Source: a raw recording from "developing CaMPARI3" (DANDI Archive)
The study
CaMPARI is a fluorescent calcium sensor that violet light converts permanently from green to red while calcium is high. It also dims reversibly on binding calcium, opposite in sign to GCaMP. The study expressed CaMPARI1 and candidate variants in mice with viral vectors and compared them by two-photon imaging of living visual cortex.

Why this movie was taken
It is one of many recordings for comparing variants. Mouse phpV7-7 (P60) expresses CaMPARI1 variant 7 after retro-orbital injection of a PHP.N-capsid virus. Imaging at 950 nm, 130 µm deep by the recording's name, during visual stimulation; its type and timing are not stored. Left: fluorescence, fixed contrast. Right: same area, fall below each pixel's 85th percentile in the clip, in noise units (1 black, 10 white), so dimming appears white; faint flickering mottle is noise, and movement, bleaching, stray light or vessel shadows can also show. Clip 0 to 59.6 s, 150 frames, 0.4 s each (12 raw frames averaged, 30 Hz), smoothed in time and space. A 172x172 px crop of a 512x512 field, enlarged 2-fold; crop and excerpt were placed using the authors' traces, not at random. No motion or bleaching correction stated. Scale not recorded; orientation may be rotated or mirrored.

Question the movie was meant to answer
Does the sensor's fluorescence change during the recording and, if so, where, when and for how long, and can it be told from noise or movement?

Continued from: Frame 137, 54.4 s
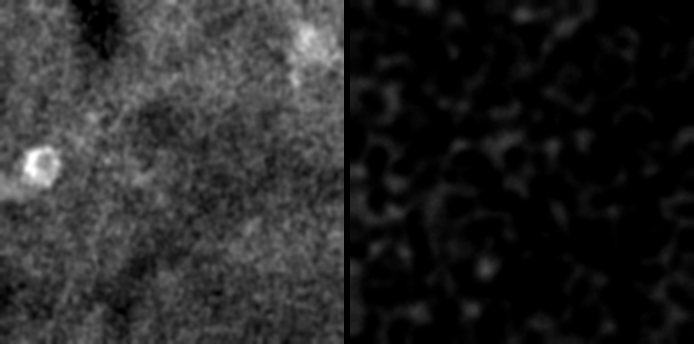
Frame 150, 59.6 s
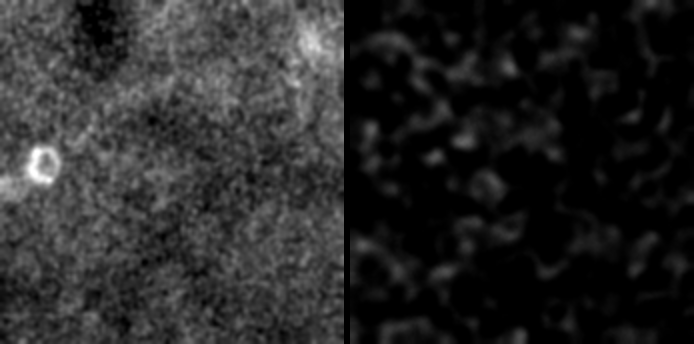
The neuropil does not dim at 59.6 s: its mean fluorescence is almost unchanged since 55 s, and the stronger mottle in the map comes with grainier fluorescence, as expected where temporal smoothing runs out at the clip's end. A network calcium response is therefore unsupported. A rounded, cell-sized patch in the central neuropil is faintly present at 58.8 s and clearer at 59.6 s. Calcium entering a dim soma could do this, but no cell is visible there and the clip ends before any recovery. The lower neuropil spot from 54.4 s is gone by 56.0 s.

A thin, curved process, perhaps a dendrite, stands out between the ring cell and the upper neuropil from 56.0 s. It can be made out faintly through most of the clip, so it is a lasting structure rather than a new arrival; its link to that cell is unproven.

The ring cell stays bright, so it shows no detectable response in the clip. Its neighbour also stays bright, with no third candidate. Its dips near 24 and 32 s remain the best evidence for reversible dimming: sideways movement is too small to explain them, though a focus change is not excluded.

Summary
Neurons in this visual cortex carry CaMPARI1 variant 7. Spiking should admit calcium, which dims the sensor; pumps and exchangers then clear it, restoring fluorescence. The ring-shaped soma stayed bright, with a darker nucleus, for all 59.6 s, so it was silent or firing too little to detect. A structure at the crop's edge, perhaps a dendrite or adjacent soma, started dim and brightened over about four seconds. It faded from 18 s to a first clear dip at 24.0 to 24.4 s and recovered by 26 s. A deeper dip began near 29.2 s, was lowest at 32 s and had largely reversed by 33.6 s; after a small sag at 36.0 s the structure rose sharply to its brightest at 37.2 s and stayed mostly bright. In the neuropil below the ring cell, a patch dimmed from about 31 s, looked like an incomplete ring at 32.4 s and had half recovered by 32.8 s. The whole field also lost fluorescence in steps, mainly at 19 to 22 s and 29 to 30 s, reaching 3% below the start and recovering only partly. Neither the cell nor the tissue moved sideways by more than a few percent of a soma's width.

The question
The movie answers this only partly. The edge structure truly changes: it loses about half its excess over the neuropil in each main dip, beyond chance variation at comparable edge sites, while the ring cell stays bright. The two dips last roughly two seconds at their deepest and about four seconds in all, respectively. Sideways movement is far too small to produce them; a focus change is not excluded. The cell-sized patch at 32 s is no deeper than several chance dips in the neuropil, including one at 53.2 s, so it cannot be told from noise. The field-wide steps are similar in all sectors and could be shared calcium, bleaching, light or blood absorption. In a shallower recording from the same mouse, somata lost about half their excess brightness over many seconds, so the sensor can report clear responses. Without stimulus times, nothing here can be attributed to vision; elsewhere, CaMPARI1 dims by about 10% in visual cortex neurons during gratings (PMC9871923).

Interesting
1. The edge structure dipped twice, about 8 s apart, while the ring cell beside it stayed bright. This could mean independent activity in neighbouring neurons. Confidence is moderate that the dips are real and low to moderate that calcium caused them. Traces from the uncropped field, aligned to stimulus times and compared with a calcium-insensitive marker, would test it.

2. A soma-like ring of dimming appeared at 32.4 s where no cell was visible. With an inverse sensor, a dim or weakly expressing neuron could be active yet inconspicuous. Confidence is low, because equally deep dips occur elsewhere by chance. Unsmoothed frames, repeated stimuli and a nuclear marker would show whether a cell lies there and responds again.

3. The brightest soma never detectably dimmed. It could be quiet, untuned to the stimulus, or so strongly expressing that the sensor buffers calcium and blunts its signal. The lack of dimming is fairly secure, since its fluctuations match noise; its cause is unknown. Simultaneous patch recording with evoked spikes, across cells of different expression, would separate these.

